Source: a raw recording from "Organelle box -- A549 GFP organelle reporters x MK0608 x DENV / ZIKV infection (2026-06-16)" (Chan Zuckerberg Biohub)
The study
Live human A549 lung adenocarcinoma cells carry one GFP organelle marker and one mCherry virus reporter. Wells combine dengue, Zika or no infection with MK-0608, an inhibitor of viral genome replication, or its solvent DMSO. The collection allows organelles and reporter to be compared across these conditions.

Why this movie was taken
It is one of nine fields of the uninfected, DMSO control well; fields may overlap and are not independent replicates. No virus or antiviral was given. Top left: GFP-SEC61B (endoplasmic reticulum), a maximum projection that may not span the cells' whole depth. Top right: label-free phase, one plane. Bottom left: mCherry pAL40, a dengue infection sensor; from general knowledge, not the record, such sensors are anchored in the endoplasmic reticulum and enter the nucleus once viral protease cuts them. Bottom right: merge, GFP green, mCherry magenta. Spinning-disk confocal, 0.353 µm per pixel. Only four frames, at 0, 6, 12 and 18 h after the first; cells can move, divide or detach unseen between them. Contrast is fixed, gamma 0.7; bright parts can saturate. Bleaching, drift and focus are uncorrected. The field was not chosen for its content and may be uneventful.

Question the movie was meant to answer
Without virus or antiviral, how do the cells, the SEC61B signal and the sensor's distribution look over 18 h, and does anything change?

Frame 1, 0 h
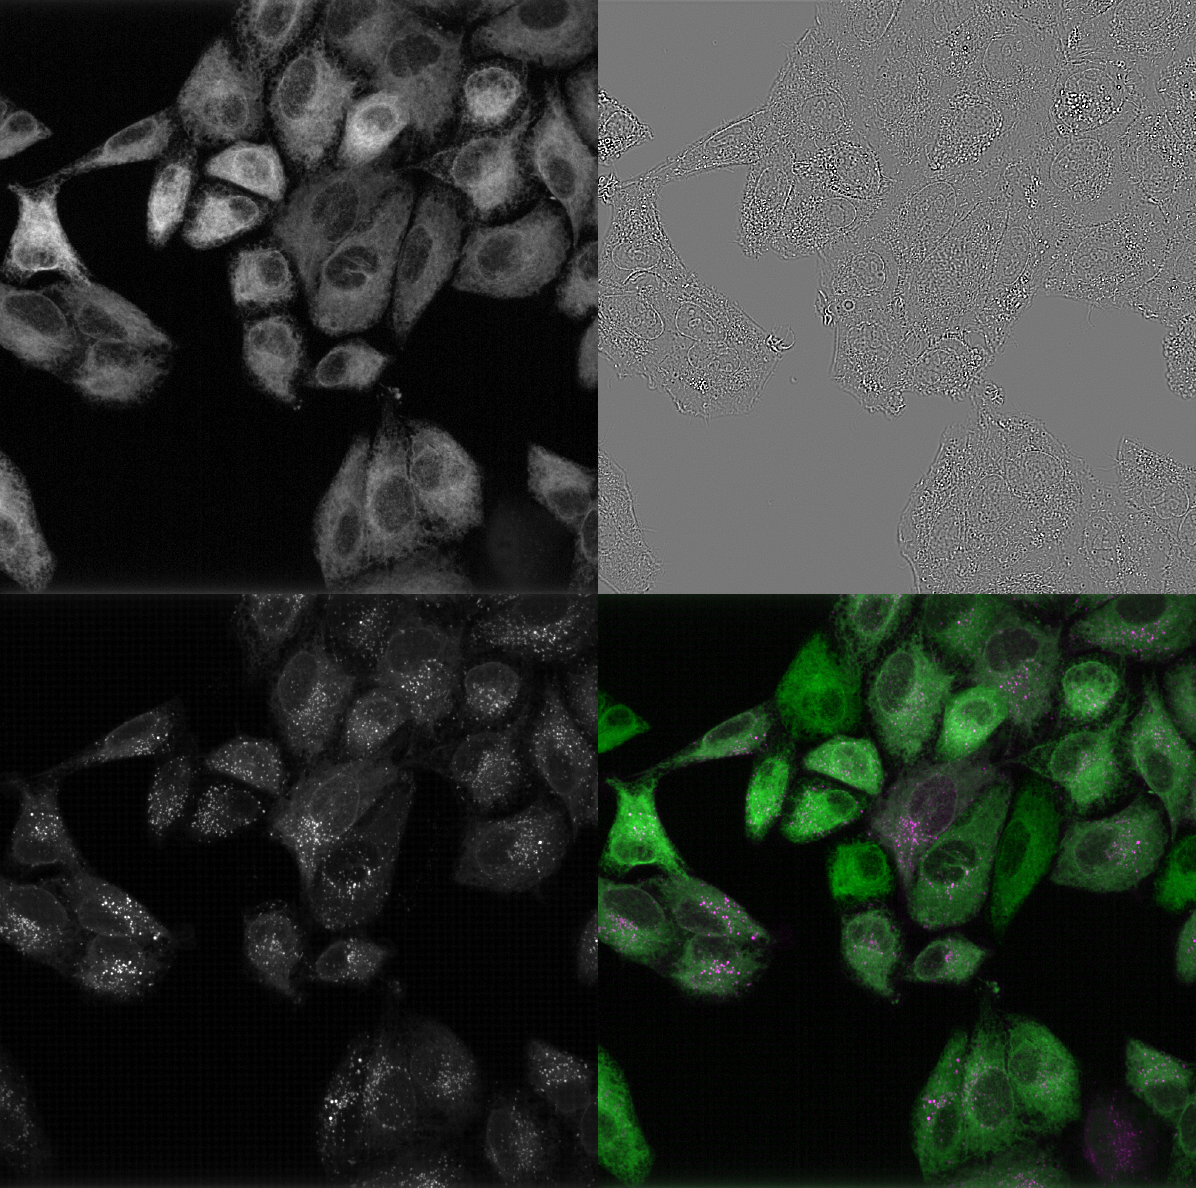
These A549 cells are growing as an uninfected epithelial sheet with open ground over about a third of the field, and their ER appears intact. SEC61B, the beta subunit of the translocon through which new proteins enter the ER, marks a network that is dense around each nucleus, continuous with the nuclear envelope and lacy toward the thin cell margins. One central cell has SEC61B-lined folds across its nucleus, probably envelope invaginations. Brightness varies between neighbours, reflecting marker expression and probably cell thickness: compact cells are brighter than spread ones. The groups are not fully isolated: slender cell processes already bridge the left-hand and lower groups to the centre, and several free tips carry ruffled lamellae.

Dengue and Zika replicate on remodelled ER membranes, and the viral protease should cut the ER-anchored sensor, freeing mCherry to enter the nucleus. Here the sensor faintly outlines nuclear envelopes and cytoplasm. Nuclei are dimmer than the cytoplasm around them, as expected without protease, but not empty: diffuse sensor signal over them is roughly 0.6 of the cytoplasmic level, against about 0.35 for SEC61B in the same nuclei. ER above or below the nucleus may therefore not explain it all; a little freed mCherry is possible. The sensor also gathers in bright, mostly perinuclear puncta, most without an obvious matching SEC61B spot. These could be lysosomes or autophagic bodies holding acid-resistant mCherry, or sensor aggregates; no marker here decides. A few cells carry SEC61B with almost no sensor, and one near the lower edge shows the reverse, so a silent sensor is informative only in cells expressing it.

No cell is clearly in mitosis. The next 18 h test how much growth, movement and handling alone alter this baseline.

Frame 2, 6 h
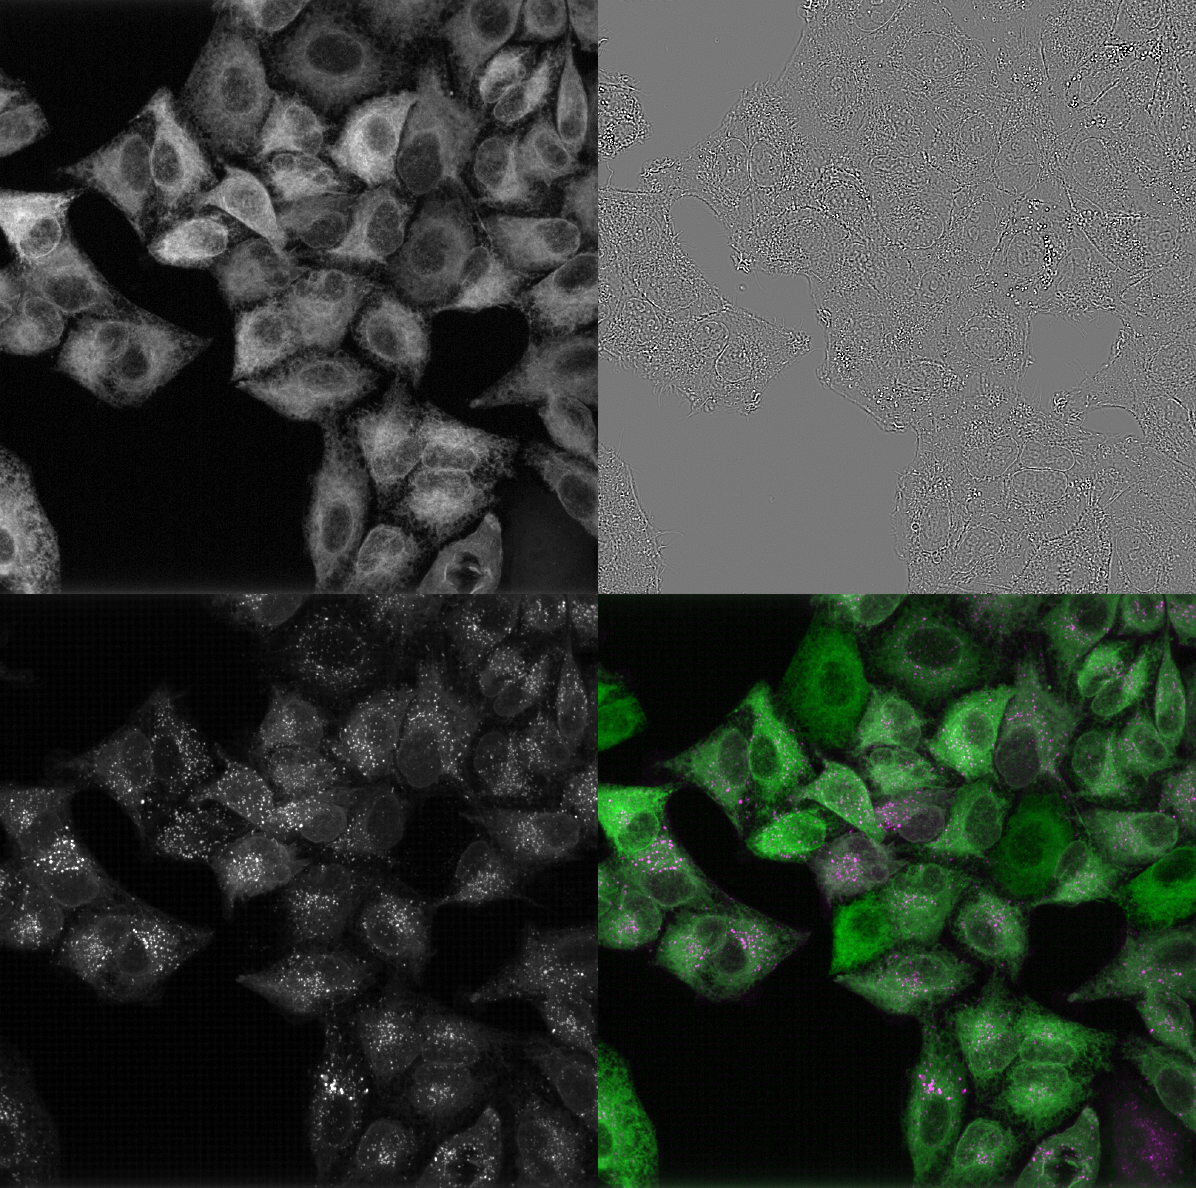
The uninfected sheet is growing and spreading, and one cell is caught dividing. At the lower edge, a tapered cell has lost its nuclear outline: SEC61B and sensor are both excluded from a clear zone flanked by bright SEC61B sheets, and phase shows a dense bar across that zone. This is probably a metaphase plate inside the spindle's membrane-free zone, as described with GFP-Sec61β in RPE-1 cells (PMC9066052). The ER there is packed aside by division, not remodelled by virus.

Bare ground falls from about 34% to 24% of the field. The central and lower groups, linked only by a narrow bridge at 0 h, are now broadly joined, and cells have divided the right-hand gap into two small holes. More cells fill the field, probably through division plus migration into view. Centrally, where one sensor-rich, SEC61B-poor cell lay, two nearby cells now share that unusual ratio, as daughters inheriting its expression would.

Elsewhere SEC61B still marks nuclear envelopes and lacy margins. The deeply folded nucleus cannot be followed with confidence.

The sensor still lacks clear nuclear accumulation, and its puncta remain mostly perinuclear, though more scattered in some cells. Diffuse sensor over nuclei is about 0.55 of the cytoplasmic level, no stronger than at 0 h. Cells lacking one marker persist, suggesting stable expression differences rather than a response.

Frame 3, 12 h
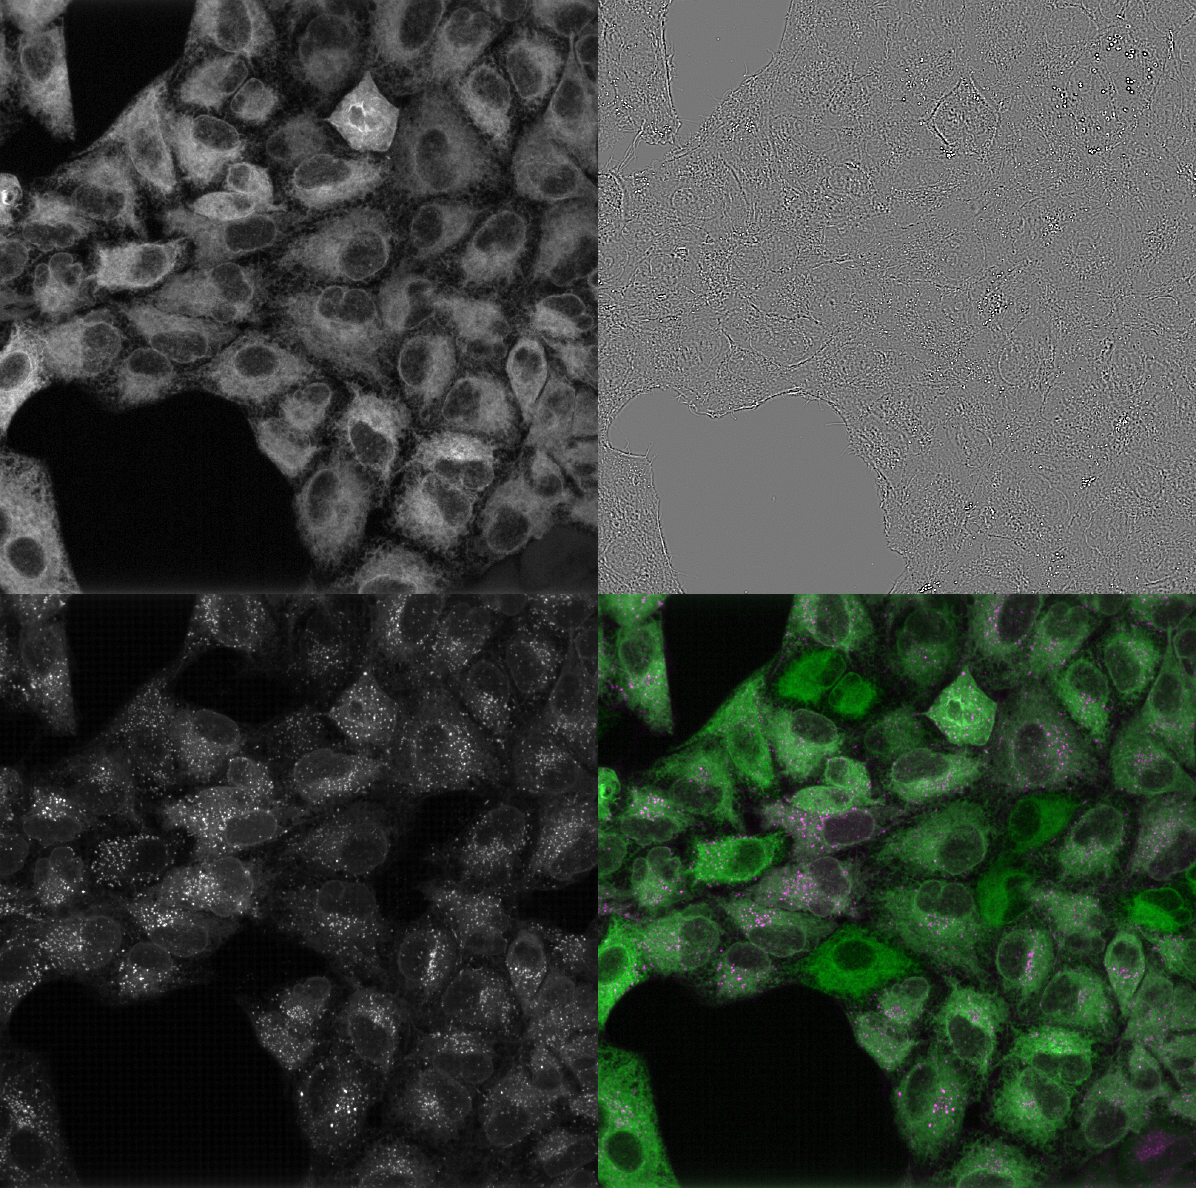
The sheet keeps closing, with bare ground down from about 24% to 14% of the field. The left-hand group, already touching the centre at its upper end at 6 h, is now broadly joined to it as the channel between them closes, and cells have covered the small right-hand holes. Bare ground remains at the upper left and below, bordered by spread cells.

Expression differences again act as lineage tags. The large sensor-silent cell at the upper margin is gone, and two small adjacent silent cells lie near its place; a second silent cell, right of centre, also seems to have become a pair. Both probably divided, although migration is possible across 6 h. The earlier sensor-rich pair remains together, supporting inherited expression.

One upper cell has become, or arrived as, a compact polygon with bright SEC61B and a small, irregular central clearing. It may be entering or leaving mitosis, or retracting under stress.

Elsewhere, ER stays reticular and nuclear envelopes stay outlined. Sensor remains in mostly perinuclear puncta. Diffuse sensor over nuclei stays near 0.55 of the cytoplasmic level, so growth alone has not mimicked protease cleavage.

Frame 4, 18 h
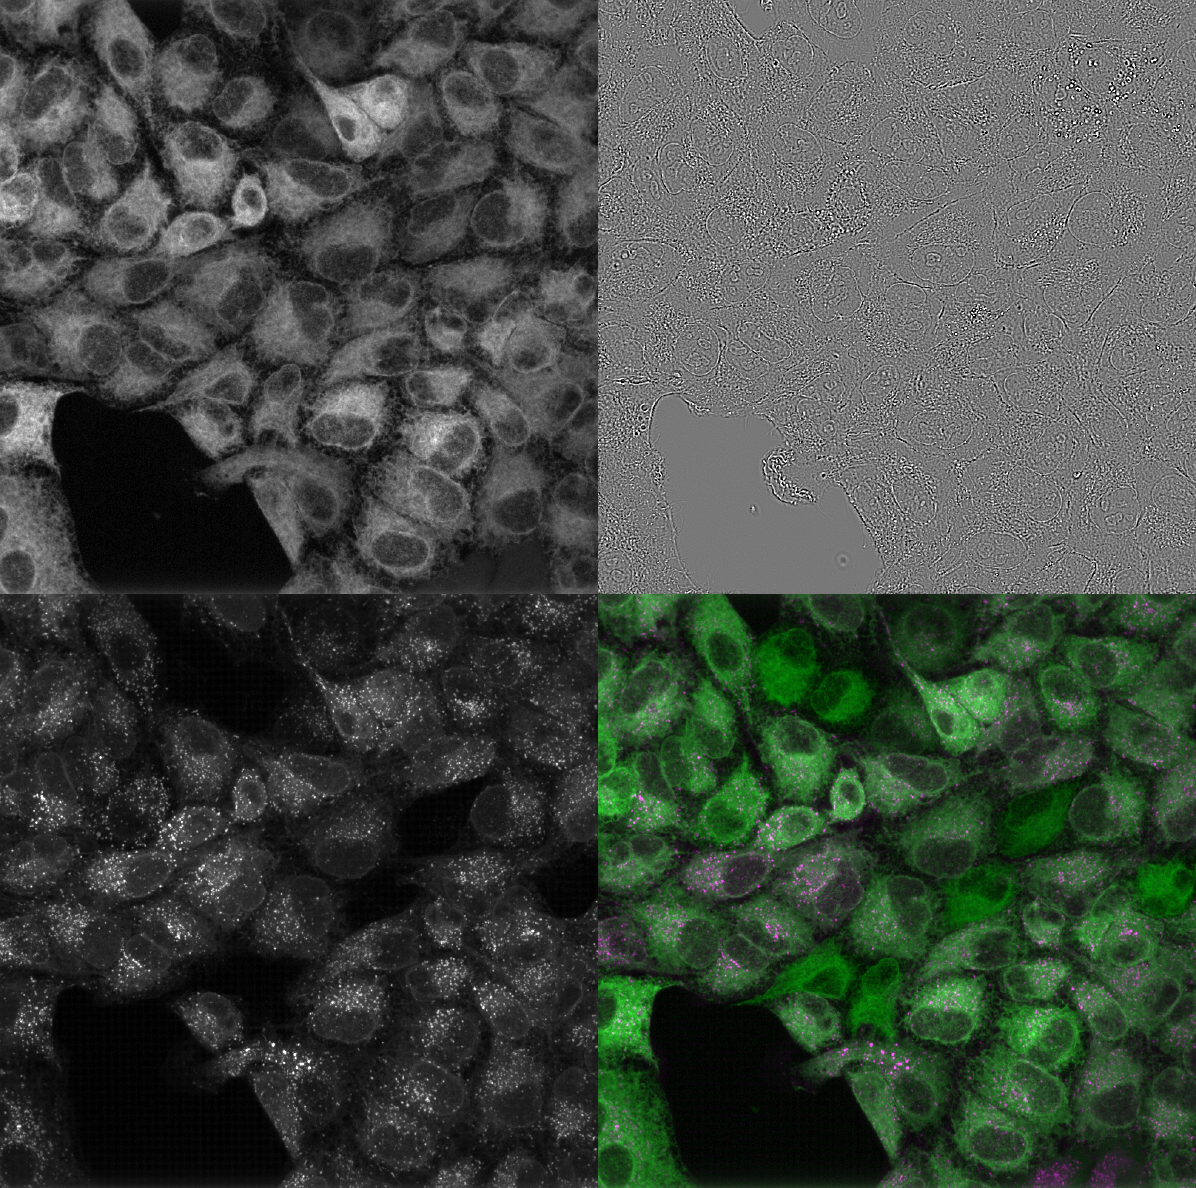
The uninfected sheet keeps growing into its remaining space: bare ground has halved to about 7% of the field as cells nearly fill the upper-left gap and narrow the lower one. The compact, SEC61B-bright cell of 12 h is replaced by two adjoining bright cells, each with a nucleus. This favours division over retraction under stress, though that mitosis itself was missed. The sensor-silent cell bordering the lower gap has likewise given way to two silent neighbours, and the earlier silent pairs persist, strengthening the case for inherited expression. The sensor-rich, SEC61B-poor cell at the lower edge may also be two now.

One cell bends across its neighbour at the gap margin and reaches over bare ground, with coarse sensor puncta in its arm. Phase shows a broad, ruffled lamella at the tip, holding faint sensor but little SEC61B, like the ruffles that fringed free edges at 0 and 6 h. It is probably a protrusion exploring the gap; retraction is possible, because one frame gives no direction, but nothing here shows death. In the centre, a small, compact SEC61B-bright cell with granular phase contrast is squeezed between neighbours; crowding or stress could explain it.

Elsewhere, the ER stays reticular and nuclear envelopes remain outlined. The sensor remains punctate, with diffuse signal over nuclei still about 0.6 of the cytoplasmic level and no clear accumulation, so 18 h of growth and imaging did not reproduce the expected protease response in this field.

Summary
These uninfected A549 cells behave as a growing epithelial sheet that spreads into free ground while keeping its ER organised. SEC61B marks a network continuous with the nuclear envelope, dense around nuclei and lacy at the margins, at all four times. At 0 h only slender bridges link the cell groups. By 6 h the central and lower groups are broadly joined, by 12 h the left-hand group has merged with them, and by 18 h only the lower gap and a small remnant of the upper one remain: bare ground falls from about 34% to 24%, 14% and 7% of the field. Division contributes alongside migration. At 6 h one lower-edge cell is probably in metaphase, its spindle zone free of SEC61B and sensor and crossed by a phase-dense bar. A compact, SEC61B-bright cell at 12 h is replaced by two adjoining bright cells at 18 h, and pairs of like-expressing neighbours appear where single cells lay; these are inferences across 6 h gaps. The sensor faintly labels nuclear envelopes and cytoplasm and gathers in mostly perinuclear puncta, without clear nuclear accumulation. One gap-edge cell extends a ruffled lamella over bare ground at 18 h.

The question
Largely answered for this field. Without virus or antiviral, cells become more crowded while SEC61B stays reticular and the sensor stays punctate and mostly outside nuclei. Nuclei are not empty: diffuse sensor over them holds at about 0.55–0.6 of the cytoplasmic level throughout, against about 0.3–0.35 for SEC61B in the same nuclei. ER above and below may not explain all of it; some freed mCherry, or different projection of the two markers, could add. Two dengue-infected fields of the collection differ plainly: most nuclei fill with sensor by 12 h, which never happens here. Diffuse sensor per cell area rises by nearly half over 18 h, but by only about 10–15% in two other uninfected fields, one given MK-0608, so the larger rise is not a general effect of time. Thickness, focus and expression mix could cause it. Brief events and division rates remain unresolved, and one field cannot represent the condition.

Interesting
1. Most sensor puncta lack an obvious SEC61B counterpart, although local SEC61B rises coincide with them somewhat more than chance (about 35% against 23%). They may be lysosomes holding acid-resistant mCherry, ER-derived autophagic bodies, or sensor aggregates. Their presence is certain, their identity is not. LAMP1 or LysoTracker staining, and blocking autophagy, would separate these. Coarse puncta occur in lower-gap cells in all four frames, but whether it is the same cell is uncertain; faster imaging would tell.

2. Sensor-silent cells appear as neighbouring pairs at 12 and 18 h, suggesting heritable silencing or loss of the reporter. I am moderately confident. Tracking every 10 minutes, then sorting silent cells and measuring reporter DNA and RNA, would test it. Such cells would be blind to infection.

3. Coarse phase-visible granules persist near the upper right at all four times. They could be lipid droplets, lamellar bodies, vacuoles or adherent debris; neither identity nor a single host cell is established. BODIPY staining, lamellar-body markers and electron microscopy would distinguish them.

